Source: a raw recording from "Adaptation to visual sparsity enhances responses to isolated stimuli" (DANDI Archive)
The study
The authors image genetically targeted neurons of the motion-vision pathways in the optic lobe of living, head-fixed Drosophila viewing light and dark patterns. They ask whether and how these neurons adapt to stimulus sparsity, that is, whether contrast changes are rare and isolated or dense. The optic lobe is built of repeating columns serving neighbouring points of the visual field, and has ON (brightening) and OFF (darkening) pathways.

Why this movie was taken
It is one of many recordings collected across cell types; nobody chose it for what it shows. Tm2 neurons (OFF-pathway medulla cells; split driver R28D05AD/R82F12DBD) express GCaMP6f, brighter when calcium rises, in a female 2-7 days old. One optical plane. Top: fluorescence. Bottom: change from each pixel's clip median (grey none, white brighter, black dimmer). The clip covers 0-59.69 s, starting 13.3 min into a 15 min recording; 195 frames, each averaging 4 raw frames at a stated 13 frames/s (the file also gives 3). Stimuli and their times are not recorded; scale unknown. Background was subtracted and the image smoothed. Large alignment jumps were undone in 114 raw frames; remaining whole-image jumps or paired black and white edges may be motion, and faint stripes stray stimulus light. Bleaching is uncorrected.

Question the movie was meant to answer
Does calcium in Tm2 neurons change during visual stimulation, and if so where, when and in which direction?

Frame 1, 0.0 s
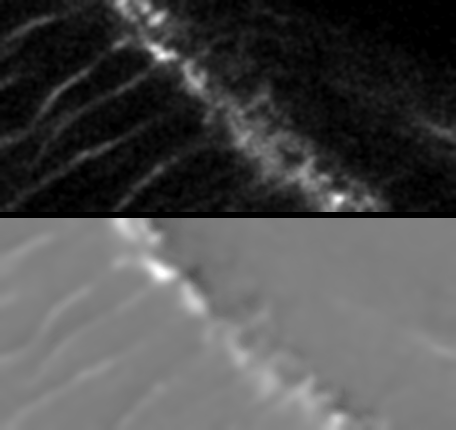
These are Tm2 neurons, columnar cells of the fly's OFF pathway. From other work, each relays excitation from the lamina neuron L2 and sends an axon to the lobula, where its cholinergic terminal contacts the dendrites of T5, the first direction-selective OFF cells [PMC6338461]. Tm2 signals in graded, mostly transient fashion: a darkening of its patch of visual field depolarises it, calcium enters, and GCaMP6f brightens, while brightening can lower calcium [PMC8371135]. The recording asks how such responses depend on whether contrast changes are sparse or dense.

Here, separate thin neurites run roughly parallel into a knotted band of arbors, and a faint labelled process can be made out beyond it. The neurites fit axons, probably one per column. The band could be a medulla arbor layer or the lobula terminal layer; labelled process beyond it slightly favours the medulla, where axons would pass onward. No cell bodies are identifiable.

The band and even the thin neurites sit above their clip median, most strongly in a few swellings. That could mean elevated calcium, but bleaching also favours early frames, and dark edges along the band's far side suggest that the optical plane or position differs from the clip's usual one. With no stimulus times, this frame gives a starting state rather than a response.

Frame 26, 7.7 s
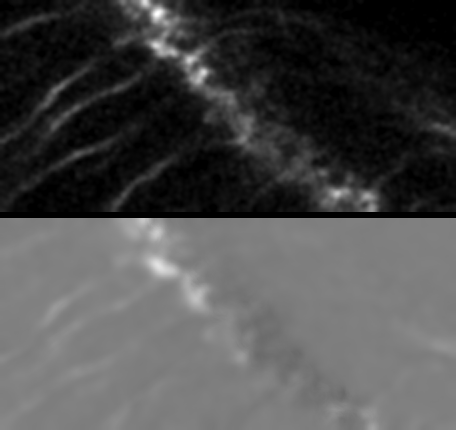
Tm2 signal rises and falls repeatedly along the band, and the change travels from column to column. The middle arbors drop by roughly 40% at 0.6, 1.5, 2.5 and 3.1 s and again around 4.0 to 4.3 s, recovering each time within a frame or two. What the arbors around the bright swellings at one end do, the arbors at the opposite end repeat about 0.3 s later. Neighbouring columns view neighbouring points, so contrast edges or bars moving across the visual field would activate Tm2 cells in this order. Stimulus times are missing, so this is a strong candidate for calcium rather than a demonstrated response.

The swellings and incoming neurites fluctuate too, the neurites by up to about a third, in the same columnar order. That does not rule out calcium: in other Tm2 recordings from this study, neurites brighten with their arbors as activity sweeps the band. Tissue tilting through focus could also sweep, but here the small sideways shifts follow the brightness poorly.

At about 7 s the arbor outlines and neurite paths change and thin processes become clear beyond the band, so the optical plane has moved a little. Those processes favour a medulla arbor layer, with axons passing onward. At 7.7 s the middle and far-end arbors dim in one step of 0.3 s, as in the earlier dips.

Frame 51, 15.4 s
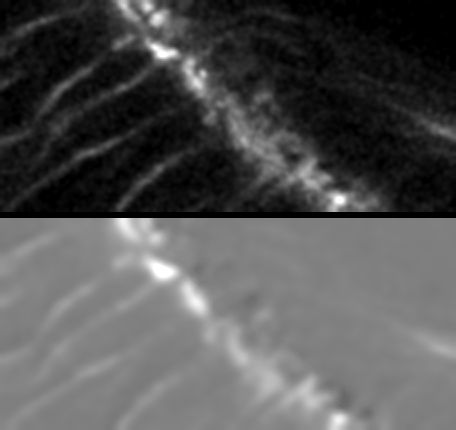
The Tm2 arbors regain signal between 7.7 and 8.0 s, when the middle and far-end arbors brighten by about half in one 0.3 s step while the swellings and neurites change little. That fits a calcium rise in a group of neighbouring columns.

Two deep dips then cross the whole band, at 9.2 to 9.8 s and at 11.1 to 12.0 s, taking the middle arbors to about a quarter of their former level. Both travel. In the first, the swelling end is already recovering at 9.8 s while the middle and far end are still dark; in the second, the swelling end falls at 11.1 s while the far-end arbors are still bright. This is the same order and roughly 0.3 s delay as in the earlier flicker. A brightening that swept across the visual field could hyperpolarise successive columns this way, since Tm2 signal falls in response to bright bars [PMC8371135].

The neurites dim as well, but the arbors keep their fine pattern and nearly their place at the bottom of each dip, so a slip out of the plane explains them less well. A tilt that sweeps through focus is not excluded. From 12.9 to 15.4 s the arbors stay bright, with only modest fluctuation.

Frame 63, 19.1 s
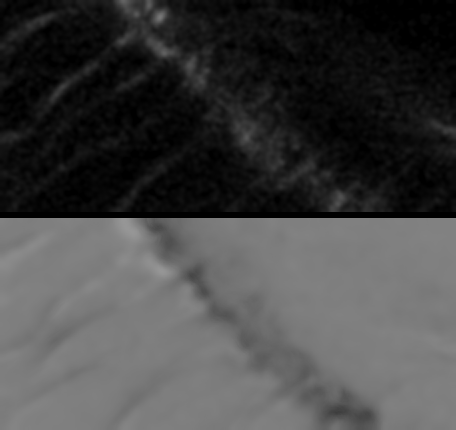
The Tm2 arbors hold a fairly high level from 15.4 to 18.2 s, broken by a brief dip of about a third in the middle arbors at 16.6 s. This is calmer than the flicker earlier in the clip.

The signal then falls across all columns, but not at once. At 18.5 s the far-end and middle arbors have dropped by a fifth to a third while the swellings have not; by 18.8 s all are falling, the far end most; by 19.1 s the band and neurites are at about a third of their level. The far end now leads and the swelling end follows, the reverse of the order at 9 and 11 s. A widespread brightening that entered from the other side of the visual field could lower calcium in this sequence, and a fall over about 0.6 s suits calcium clearing and GCaMP6f decaying.

The arbors and neurites have hardly moved by 19.1 s, so a sideways slip does not account for the loss. A tilt in depth, or less light reaching or leaving the tissue, remains possible because every labelled structure dims.

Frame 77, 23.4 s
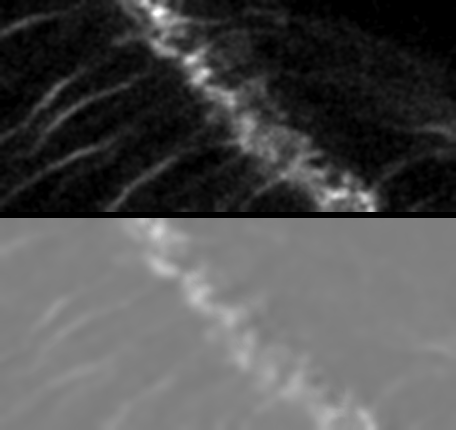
Tm2 arbors nearly lose their signal, with the band at about an eighth of its former level from 19.7 to 20.3 s, then recover in order. The far-end arbors brighten first, at 20.6 s, the rest follow at 20.9 s, and by 21.2 s the whole band and most neurites have returned. The fall also began at the far end. Because neighbouring columns view neighbouring points, a brightening and then a darkening crossing the visual field could lower and raise calcium in this sequence.

While dark, the faint band and neurites sit displaced together, and they are back in place when signal returns. Brain movement, or alignment failing on so little signal, may therefore contribute. The same arbor outline is recognisable at 21.2 s, so the loss was reversible.

A smaller dip follows the same path. At 22.2 s the middle and far-end arbors lose about half their signal while the swellings hold; at 22.5 s the swellings dim as the far end recovers. That handover between columns suits calcium better than a uniform loss of focus. By 23.4 s arbor shapes have changed and another neurite has come into view, so the plane has also shifted, and the bright band there may owe something to better focus.

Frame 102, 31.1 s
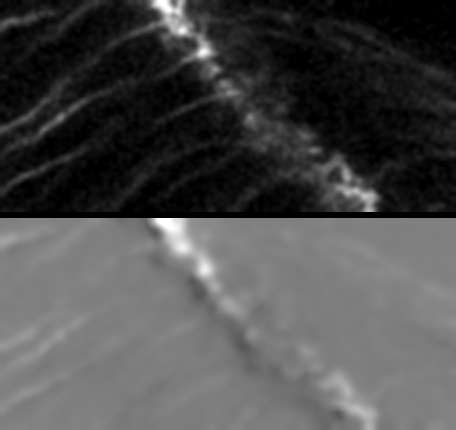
Tm2 arbors keep brightening and dimming by tens of percent within 0.3 to 0.6 s, and the changes run from the far-end arbors to the swelling end about 0.3 s later. At 26.8 s the far-end and middle arbors are low while the swellings are still bright; at 27.1 s they recover as the swellings dim. At 28.3 s the far end dips first, and at 28.6 s it is bright again while the swellings are low. Contrast edges moving across the columns would produce such a handover, in the direction opposite to that in the first seconds of the clip.

The middle arbors show no slow fade. They fluctuate around a similar level until 30.8 s and then lose nearly half their signal in one step at 31.1 s, together with the far end, while the swellings stay bright. Rapid change of this kind suits the mostly transient Tm2 signal.

Plane drift runs alongside: between about 23 and 29 s arbor outlines change gradually and neurites become traceable into individual arbors, so levels at the start and end are not from quite the same parts of these cells. The neurites meeting separate arbors support the one-per-column reading, and the processes beyond the band again favour a medulla layer.

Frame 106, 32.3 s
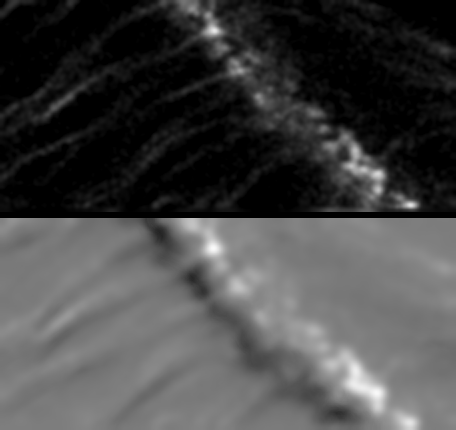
The largest change here is not in the Tm2 cells. Between 32.0 and 32.3 s the arbors, their loops and the incoming neurites all step together by the same amount, and the margin uncovered on one side is filled in rather than showing tissue. That points to a jump in image alignment, so the apparent strengthening of the whole band is not depolarisation.

Before the jump the cells themselves change. The far-end arbors dim at 31.7 s and recover at 32.0 s, while the swellings are still fairly bright at 31.7 s and dim at 32.0 s. The middle arbors brighten slightly and then fade. This again looks like activity handed from the far end toward the swelling end in about 0.3 s, as expected if a moving contrast crossed their visual fields. Some neurites change with their columns, which calcium in the same cells could also cause. One short cycle is weak evidence alone, and a slight tilt through focus remains possible.

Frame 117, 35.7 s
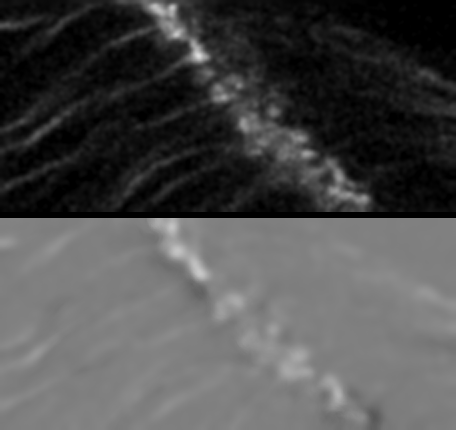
The image keeps switching between two fixed positions: offset from 32.3 to 33.5 s, back at 33.8 s, offset at 34.2 to 34.8 s, back at 35.1 s, offset at 35.4 s and back by 35.7 s. The step is the same size each time and carries every labelled structure, so it is best read as alignment error and says nothing about the Tm2 cells.

Within each stay, the cells can be compared. From 32.9 to 33.2 s the middle arbors nearly double and the far-end arbors rise strongly; at 33.5 s the far end has lost more than half its signal while the swellings have brightened. The same sequence recurs at 34.5 to 34.8 s: far end and middle bright first, swellings bright and far end dim 0.3 s later. Columns seeing a moving contrast in turn would respond this way, and the order matches that between 23 and 31 s.

Neurites fade and brighten with their columns. Calcium in the same cells or tilt through focus could do that, but a tilt would have to reverse repeatedly in step along the band. The arbors seen at 33.8, 34.2 and 35.1 s are dim and partly blurred, so those levels are less certain.

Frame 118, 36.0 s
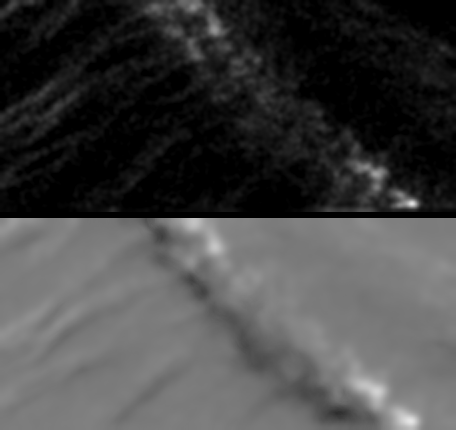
This frame does not report a visual response by the Tm2 cells. Within about 0.3 s every labelled structure becomes weaker and doubled: some neurites run as close pairs and the band forms two strands, separated by the same step as in the earlier jumps between two image positions. The frame probably averages raw frames from both positions, so smearing alone would dim the middle arbors and erase their knotted detail.

A calcium fall in the middle columns could be hidden here, since brightening can hyperpolarise Tm2, but it cannot be separated from the smearing. The dark strip where the band had been and the bright edge beyond it are displacement.

The far-end arbors look bright, with another arbor apparently entering view. Their strong difference signal is largely displacement too, so it is not evidence of depolarisation in those columns.

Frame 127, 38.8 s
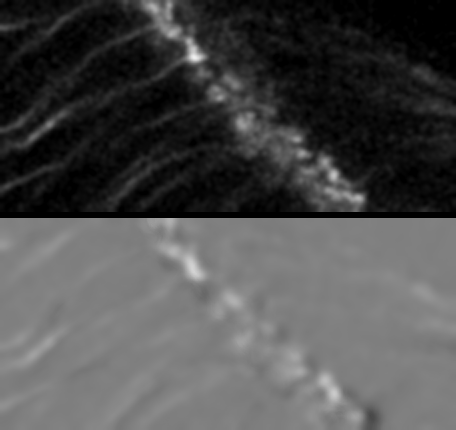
A dip in Tm2 signal travels along the band from the far-end arbors toward the swellings. From 36.3 to 38.5 s the image holds one offset position, so this stretch can be compared. The far-end arbors weaken by 37.2 s and are down to about a quarter of their 36.3 s level at 37.5 s, while the swellings are still bright. At 37.8 s the extreme end is already recovering and the middle arbors reach their minimum. The swellings are lowest at 37.8 to 38.2 s, after the middle and far end have begun to return, and are bright again at 38.5 s.

A local brightening moving across the visual field would hyperpolarise successive columns in this order, and the middle neurites dim at the same time as their arbors, as expected if calcium falls in whole cells. Tilt sweeping through focus is the alternative; some loop detail is lost at the deepest point, though low signal blurs it too.

The rapid return of detail at 36.3 s supports reading 36.0 s as smearing. By 38.8 s the image is back at its usual position, so the loss of dark and bright flanks is realignment, and most of the band lies modestly above its median.

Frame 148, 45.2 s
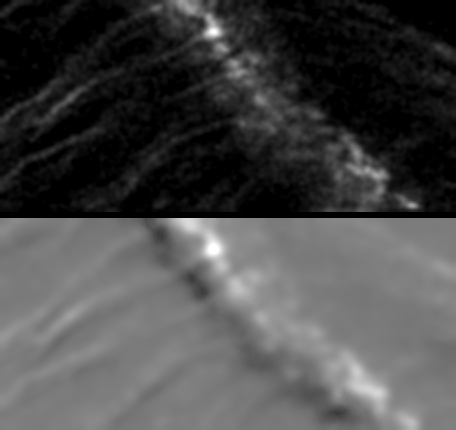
A clear dip crosses the Tm2 columns here. At 40.6 s the far-end arbors lose more than half their signal while the swellings remain bright; at 40.9 s the far end is already recovering as the middle arbors, swellings and their neurites go dim; the swellings return at 41.2 s. This order, far end first, fits a brightening that moved across the visual field and lowered calcium column by column. A simultaneous loss of focus would not hand over in this way, although a sweeping tilt could.

From 41.8 to 44.9 s the far-end arbors are bright on average, well above their 38.8 s level at times, but they hold no plateau: they dip at 42.8 and 44.0 s, and the swellings brighten in the frames when they dip. Repeated contrast edges would explain such alternation better than one sustained response. The middle arbors fluctuate around a level similar to that at 38.8 s.

At 45.2 s the image jumps again to its offset position, carrying the neurites along and bringing another arbor into view, so the dark flank is displacement. The far-end arbors are dimmer and partly smeared there, which prevents a calcium reading.

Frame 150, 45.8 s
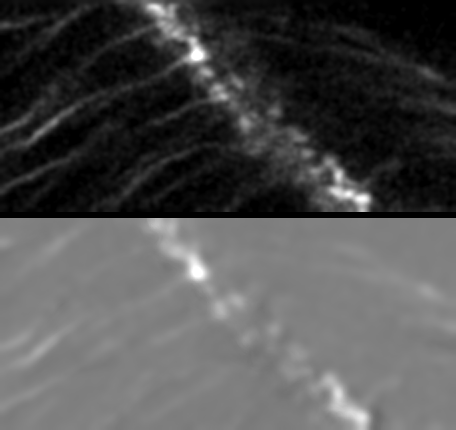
Most of the brightening of the Tm2 band by 45.8 s comes with the image returning to its usual position, so it cannot be read as depolarisation. In the last step of about 0.3 s the whole band, its neurites and the processes beyond move back together and sharpen, and the dark flank disappears. The blurred middle at 45.2 and 45.5 s suggests that those frames mix some raw frames from both positions.

Before the return, while the image stays offset, the far-end arbors brighten at 45.5 s as the swelling dims slightly and loses its compact shape. Columns seeing opposite contrast changes could do this, but the mixing also alters shapes, so it is a weak candidate.

Once realigned, the far-end arbors and swelling stand well above their clip median, at about the levels they had before the jump. The dimmer far end at 45.2 s may therefore be mostly smearing, although a brief calcium dip there is not excluded.

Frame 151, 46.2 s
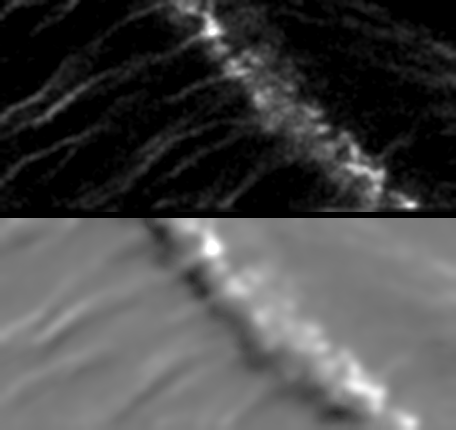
The image has stepped back to its offset position, so this change is not a shared depolarisation of the Tm2 cells. Within about 0.3 s the swelling, its neurite and the far-end loop move together with their arrangement intact, and another arbor enters view. The dark strip along the band's neurite side marks where the arbors had been. The step has the same size as before, which points to alignment rather than to the brain.

Matching the same structures across the jump, the far-end arbors and swelling are about a third to a fifth dimmer, while the middle arbors are about as bright as before and remain sharp. Columns seeing different contrast changes could do this. The arbors keep their detail, so blur does not explain the dimming, but one pair of frames cannot separate calcium from a small change of depth.

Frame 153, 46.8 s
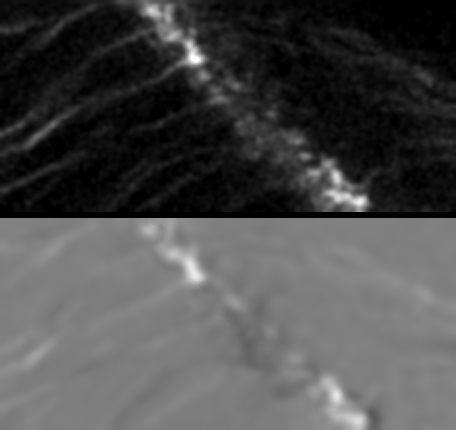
The Tm2 middle arbors lose about a third of their signal by 46.8 s compared with the same position a second earlier, and the neurites that feed them fade in step. The far-end arbors and the swelling stay bright. Brightening limited to the middle columns' visual field could lower calcium in this group alone, including in their neurites, while a local change of focus is the alternative. The far-end loop and the swelling are sharp at 46.8 s, so focus is not lost generally.

The dimming at 46.5 s is different. There the arbors, swelling and neurites are doubled and blurred together, with some neurites as close pairs, because raw frames from two image positions were probably averaged. It is not evidence of hyperpolarisation. By 46.8 s the image is back in about its usual position; a small dark edge beyond the far-end arbors shows that a little displacement remains.

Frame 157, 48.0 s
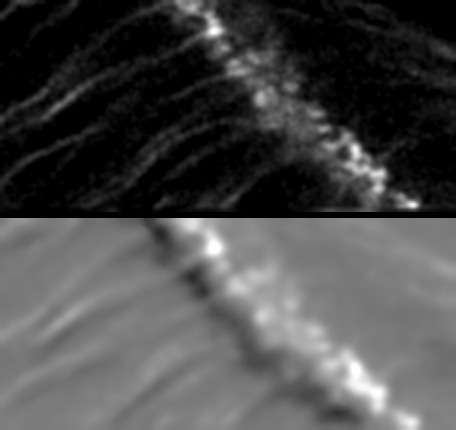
The Tm2 middle arbors recover by about three quarters between 46.8 and 47.1 s, a good candidate for a calcium rise. Their swellings stay in place, the neurites beneath them brighten with them, and the far-end arbors rise by about a quarter, while the swelling end dims slightly. A darkening that reached the middle and far-end columns but not the swelling end could depolarise the cells in this pattern. A slight tilt into focus is the alternative, although detail was already sharp at 46.8 s.

The next frames cannot be read for calcium. At 47.4 and 47.7 s arbors dim, blur and appear doubled, with the far-end loop seen twice, as expected when raw frames from two image positions are averaged. By 48.0 s the same arbors, swelling and neurites are sharp but offset together, and the dark flank marks that alignment shift. The middle arbors there have about their 47.1 s brightness; whether they stayed high throughout is unknown.

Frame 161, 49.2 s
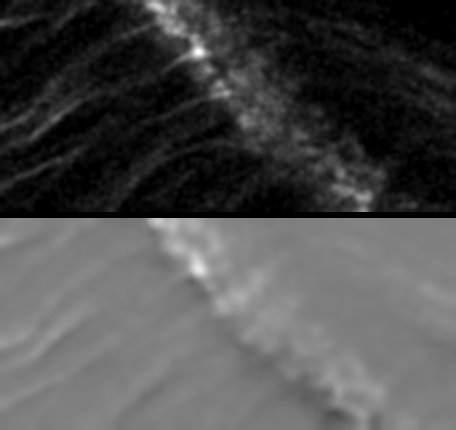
The Tm2 middle and far-end arbors dip and recover together while the image holds one offset position from 48.0 to 48.9 s. By 48.3 s the middle arbors have lost about a quarter and the far end about a fifth, and the neurites beneath the middle fade too, while the swelling end brightens slightly. By 48.9 s the middle is back to about nine tenths of its starting level and the far end has fully recovered. A brief brightening in those columns' visual field, lowering calcium for a few tenths of a second, would fit. The opposite small change at the swelling end argues against an overall loss of light, but a slight tilt could mimic it. No lasting decline of the middle arbors is evident.

The abrupt dimming of the far end at 49.2 s is probably not hyperpolarisation. The band steps back toward its neurites, the far-end arbors appear as faint, overlapping outlines and detail smears elsewhere, as expected if raw frames from two image positions were averaged.

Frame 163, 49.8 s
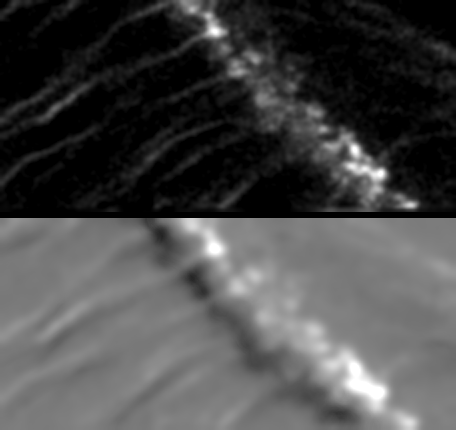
The strong brightening by 49.8 s is mostly recovered sharpness, not depolarisation of the Tm2 cells. At 49.5 s the swelling and most neurites nearly fade, some neurites appear as close pairs, and the far-end arbors form overlapping loops, consistent with averaging across two image positions. About 0.3 s later the swelling, its neurite and the far-end arbors are compact again and offset together, with another arbor visible beyond them. The dark strip on the neurite side marks where the band usually lies, so it reports alignment.

Compared with 48.9 s, the last sharp frame in this position, the far-end arbors are as bright or slightly brighter, while the middle arbors and the swelling are modestly dimmer. Different columns may be at different points of their response, but differences of this size between two frames do not establish a calcium change.

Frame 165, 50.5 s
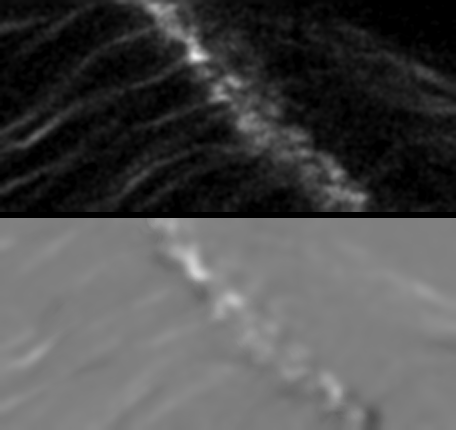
The Tm2 far-end arbors give a good calcium candidate here, a fall of about a third between 49.8 and 50.2 s. The image holds its offset position and the loop stays legible, the middle arbors dim by less than a fifth, and the swelling brightens slightly. A local brightening could hyperpolarise the far-end columns first, or a preceding OFF response could be decaying. The neurites beneath the middle fade too, which calcium in the same columns or a slight tilt could explain.

By 50.5 s the image is back near its usual position, carrying the neurites along and largely removing the dark flank. The middle arbors are bright again, while the far-end arbors have only partly recovered and remain dimmer than they were in this position at 46.8 s. Lower calcium may therefore have lasted a few tenths of a second there, but a dark edge beyond them shows residual displacement.

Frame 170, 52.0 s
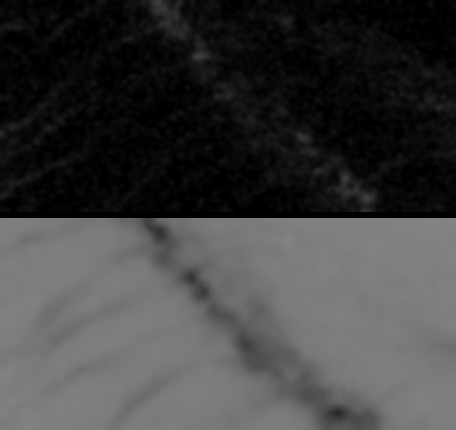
The Tm2 far-end arbors give a good calcium candidate just before signal is lost everywhere. Between 50.5 and 50.8 s they brighten by about half with their loop in nearly the same place, while the middle arbors dim by about a fifth and the swelling slightly. By 51.1 s about a third of that peak has already gone, as a transient response would. A local darkening could depolarise those columns this way, but a thin process also appears beside them, so a small focus change may contribute.

From 51.1 to 52.0 s all columns fade together, the band losing around half its signal in the first 0.3 s step and ending at about a fifth. Neurites and the processes beyond the band fade as well. The smooth decay suits calcium clearing with GCaMP6f following, as after a widespread brightening. The same swellings, loop and neurites stay faintly recognisable in place and are not blurred, so tissue leaving the optical plane is a poor explanation. The fall is large and shared by every structure, however, so a loss of excitation or collected light cannot be excluded.

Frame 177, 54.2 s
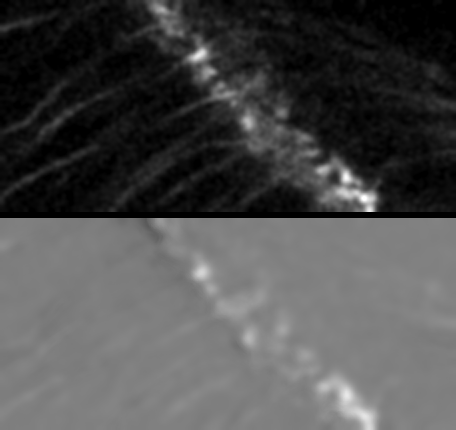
The Tm2 cells stay almost dark in every column until 52.9 s and then regain signal in a single 0.3 s step, band and neurites together at 53.2 s. The return is quicker than the loss, as expected when calcium enters and GCaMP6f brightens faster than it decays. A widespread brightening holding Tm2 calcium low, ended by a darkening, would fit. The same swellings and end arbors stayed faintly visible in place throughout, so loss of focus fits less well; a temporary loss of light remains possible because every structure was affected.

Recovery is uneven. The far-end arbors are brightest at 53.5 s. At 53.8 s the swelling and its neurites rise as the far end dims; at 54.2 s the middle and far-end arbors are bright and the swelling has faded. Here the far end follows the swelling end by about 0.3 s, so a moving contrast may again be crossing the columns, now in the opposite direction to that seen at 40 s. Arbor and neurite outlines also change between 53.5 and 54.2 s, so the optical plane is shifting at the same time.

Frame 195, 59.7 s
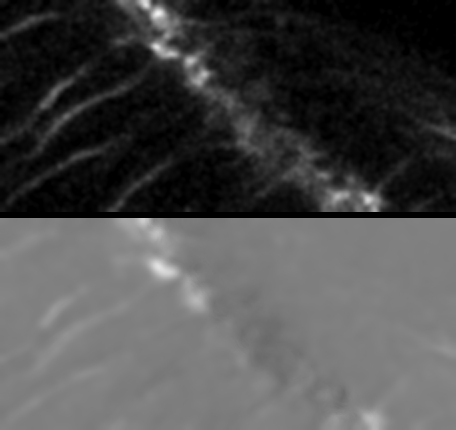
Tm2 signal again passes from column to column, now from the swelling end to the far end. The swellings peak at 55.1, 56.3, 56.9, 57.5 and 59.1 s, and each time the far-end arbors peak one step, about 0.3 s, later; the middle arbors rise with or between them. This explains why the middle and far end are dim at 56.9 s, bright at 57.8 s and dim again by 58.8 s while the swellings seem to change less. Contrast edges moving across the visual field would activate neighbouring columns in this way, with GCaMP6f decaying between them.

Neurites brighten and fade in the same order, as calcium in whole cells would produce. After about 55.5 s the arbors keep nearly the same outline and place, so the cycles cannot be put down to large movement, though a rocking tilt through focus could imitate them.

At 59.7 s the middle arbors lie below their clip median and the swellings are bright, the same phase of the cycle as at 56.9 s. The outlines resemble those seen around 8 s, so the plane has returned near that depth. The travelling pattern makes calcium changes in Tm2 likely here; without stimulus times they cannot be tied to a stimulus.

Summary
Tm2 neurons carry OFF-pathway signals. From other work, they relay L2 input, brighten to darkening and dim to brightening of their patch of visual field [PMC8371135], and excite T5 in the lobula [PMC6338461]. Here, parallel neurites, probably one per column, meet a band of arbors, with fainter processes beyond it. A medulla layer seems likelier than lobula terminals, but is unproven.

Signal fluctuates by tens of percent within 0.3 to 0.6 s and travels along the band. From 0 to about 13 s the swelling end leads the far-end arbors by roughly 0.3 s, including two deep dips at 9.5 and 11.7 s. From about 15 to 45 s the far end leads. From about 54 s the swelling end leads again. Neurites follow in the same order. Signal was nearly lost everywhere from 19.4 to 20.3 s and from about 52.0 to 52.9 s, then recovered. Between 32 and 50 s the image switched between two fixed positions, best explained by alignment error. The optical plane drifted between 23 and 29 s; by 59.7 s it resembled that around 8 s.

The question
The movie answers this in part. Tm2 fluorescence rises and falls in all columns, and the orderly passage along the band, in both directions, is what moving contrast would produce in a retinotopic array. Other Tm2 flies of this study show brightening sweeping the band in either direction within about a second, neurites included. Calcium change is therefore the likeliest reading of the travelling flicker, but stimulus times are missing, so no visual response is proven, and tilt sweeping through focus remains an alternative. The flanked bands at 45.2 and 48.0 s and the doubled arbors at 46.5, 47.4 and 49.5 s report alignment. In the loss at 52 s the structures stay sharp and in place, which argues against defocus and leaves a widespread calcium fall or a loss of light; at 20 s the image was also displaced.

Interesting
1. The order of activity along the columns reversed twice, near 13 to 16 s and near 53 s. This could mean patterns moving in opposite directions; confidence is moderate. The stimulus log would test it, and a calcium-insensitive red fluorophore in the same cells would separate calcium from tilt.

2. The two near-complete losses decayed over about half a second to a second and recovered faster, in the first case starting at the far end. A full-field brightening could do this, but the depth of the fall and its spread to all structures leave lost light open. Confidence is low. Recording laser power and the red reference would decide.

3. The arbors at one end form compact swellings with traceable neurites, whereas the middle ones are usually diffuse. The plane probably cuts curved columns at different depths; real differences in arbor structure are less likely. A z-stack with single-cell labelling and a neuropil marker would test this and identify the layer.

